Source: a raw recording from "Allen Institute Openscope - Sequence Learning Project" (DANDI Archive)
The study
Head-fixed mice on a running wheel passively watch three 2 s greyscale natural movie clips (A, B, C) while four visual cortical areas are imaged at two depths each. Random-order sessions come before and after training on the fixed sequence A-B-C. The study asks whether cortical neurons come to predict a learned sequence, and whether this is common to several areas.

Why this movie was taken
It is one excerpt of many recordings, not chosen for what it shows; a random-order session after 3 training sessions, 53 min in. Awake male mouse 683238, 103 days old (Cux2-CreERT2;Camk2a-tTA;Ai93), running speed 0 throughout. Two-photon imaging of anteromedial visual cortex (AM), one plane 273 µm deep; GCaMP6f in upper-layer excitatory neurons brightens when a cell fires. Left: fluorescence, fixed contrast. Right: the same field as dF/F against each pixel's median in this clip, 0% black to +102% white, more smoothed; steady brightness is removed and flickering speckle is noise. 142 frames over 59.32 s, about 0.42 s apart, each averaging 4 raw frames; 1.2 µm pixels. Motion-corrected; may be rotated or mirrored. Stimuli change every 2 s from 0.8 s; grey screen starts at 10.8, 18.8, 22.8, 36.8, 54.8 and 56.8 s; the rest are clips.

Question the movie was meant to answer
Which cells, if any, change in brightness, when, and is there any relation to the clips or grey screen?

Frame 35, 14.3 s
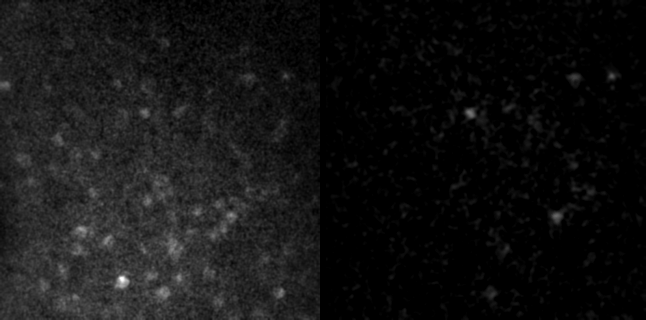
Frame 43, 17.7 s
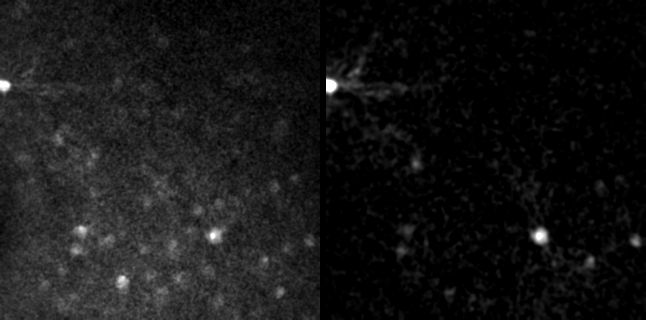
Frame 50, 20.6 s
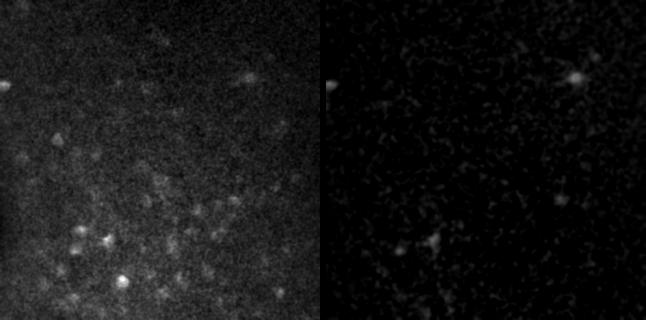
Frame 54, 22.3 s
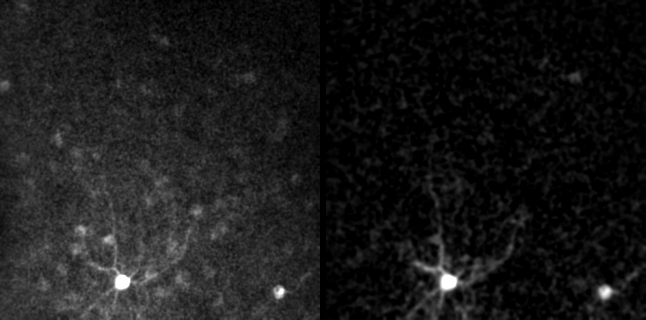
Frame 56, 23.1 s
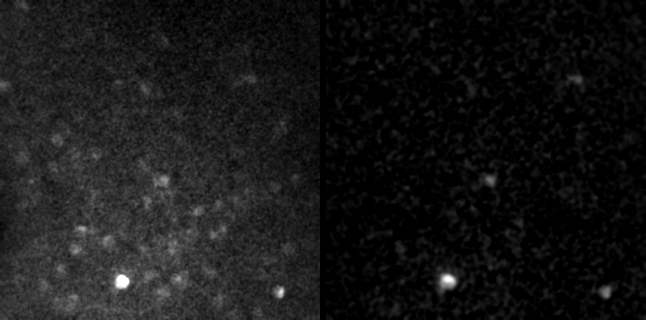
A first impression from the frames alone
One neuron rises late in grey periods and in no clip. Seen: this soma rises at about 12.6, 20.6, 23.6, 38.7 (weakly) and 57.6 s, in five of six grey periods, usually 0.7-1.5 s after grey onset. It has no new rise in any clip. Known: luminance offset responses in visual cortex are usually faster. Inference: it may follow release from clip-driven suppression, adaptation, elapsed time without a clip, or arousal. It was silent in the grey at 54.8 s and rose in the grey that followed directly at 56.8 s, so total time in grey may matter more than the grey onset.

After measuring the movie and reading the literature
One visual neuron turns on during grey pauses
In one minute of recording, one neuron in a mouse's visual cortex became active about a second into five of six grey-screen periods and began no new activity in film clips, but it did nothing in six grey periods filmed five days later.

Not testable here: the whole session, pupil and eye movements, and spikes. One test went against a lasting response: five days later the same place in the tissue matched well but showed nothing in six grey slots, as did 20 of 57 cells overall (at most 10%).

Within this minute the first reader saw correctly. A real soma in the upper right rises in 5 of 6 grey slots and makes no fresh rise in 23 clip slots. Within grey the signal reaches 21-57%, first standing out 0.8-1.5 s after onset. It is silent in the grey at 54.8 s. After the 22.8 s grey, activity carries over into clip B and peaks there at about 70%; one 22% step sits at the boundary and frame averaging cannot assign it.

Mask, ring, neuropil weight and motion do not explain it, though over-subtraction can remove one of the small rises. Corrected for choosing one cell among 61, p is 0.0011 for grey, or 0.0026 allowing any label. With the stimulus clock shifted by +0.2 s these become 0.033 and 0.091; with -0.2 s they fall. My first version of this test was invalid and is replaced. The same scan recovers clip-preferring cells.

Field brightness and the number of active cells do not follow the target. One separate soma also rises only in grey; another spot 35 um away may be the target's own process. Of four other random-order movies, one, from another mouse and area, has three grey-preferring spots among 76; three have none at p<0.01. The A-B-C training movie does not contain this soma.

The best reading, about 60% likely, is a stimulus-off neuron, quiet during images and slowly active without them. PMC12094227 describes such neurons, pyramidal ones included, in all mouse visual areas and more in higher ones. What is left as new is a single example with 2 s movies in AM. Seen: one cell's grey preference and slow onset. Untested: suppression by clips, arousal, expectation. A fixed timer of total grey time fails, since the double grey passed 0.8-1.5 s in silence and the rise came at 2.4-2.8 s. Locking to the 2 s beat or to the preceding clip rests on single events. No source paper was found. Aligning the full session to every grey slot, by preceding clip and pupil, would decide it.

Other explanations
1. Arousal, pupil or eye movement in grey, about 14%. For: unmeasured; wheel speed 0 excludes only running. Against: no field-wide or population rise in grey, though a few cells could still be affected.

2. Delayed OFF response to the last clip frames, about 10%. For: four rises follow directly on A or B. Against: slow (0.8-1.5 s); the 57.6 s rise came 2.4-2.8 s after the last clip; the single C-to-grey transition gave none (n=1).

3. Chance, about 10%. For: six grey slots only, no repeat in the later session, p up to 0.091 in the worst clock and label choice. Against: p=0.0011-0.0026 at the stated clock.

4. Neuropil or out-of-focus light, about 3%. For: a halo about the soma; local ring rises up to 8%, correlation 0.69. Against: soma peak 70%, survives over-subtraction.

5. Fixed total time in grey, as the reader suggested, about 2%. Against: rises at 0.8-1.5 s in four single greys, but silent at those times in the 54.8-58.8 s grey.

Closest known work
PMC12094227 (opened; Sci Adv 2025): nearest. Neuropixels, mice in image change detection. Two clusters suppressed by images and raised in grey intervals and omissions; one steps, one ramps through grey until the next image. Include pyramidal cells, occur in all visual areas, larger share in higher areas than V1. Same: higher visual cortex, slow growth in grey, falling when images return. Differs: 250 ms images, a task, spikes, many cells. Left as new: only an example with 2 s movies, passive viewing and calcium imaging in AM.

PMC7043888 (opened): ramping in grey and omissions is prominent in VIP cells and rare in excitatory cells; excitatory offset responses mentioned.

PMC10849505 (opened): L2/3 V1 after sequence training; counts 'gray responsive' cells and reports temporally specific grey activity. Differs: V1, gratings, regular 800 ms grey.

PMC11787536 (not opened; search abstract): omission signals in VIP and excitatory neurons.

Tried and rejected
Neuropil weights 0-1.5, two rings, two radii: rejected as the cause. Motion, repeated frames: rejected. Field-wide brightening or synchrony: absent. Lateness imposed by the method: other cells' grey onsets spread over the slot (16, 11, 12, 16 per half-second). Stimulus clock +/-0.2 s: grey preference stays, but significance changes. My own family-wise test in a check: invalid (its threshold lay below the smallest value attainable), redone in a check. My earlier statement that the soma is missing from both same-mouse movies: wrong for rec_16014904, where the patch matches at r=0.92. Slow decay (tau 1.5-1.7 s; median of other cells 0.77 s): firing tapering into clips or a slow signal, unresolved.

Processing: averaging 4 raw frames blurs timing by about 0.4 s, enough to move the clip-edge step but not to create 0.8-1.5 s delays or grey preference. The right panel's median baseline cannot create it, since the left panel shows the same. Motion correction leaves at most 0.2 px. Excerpting is the real risk: one minute, 31 partial or complete slots, a cell chosen by eye.

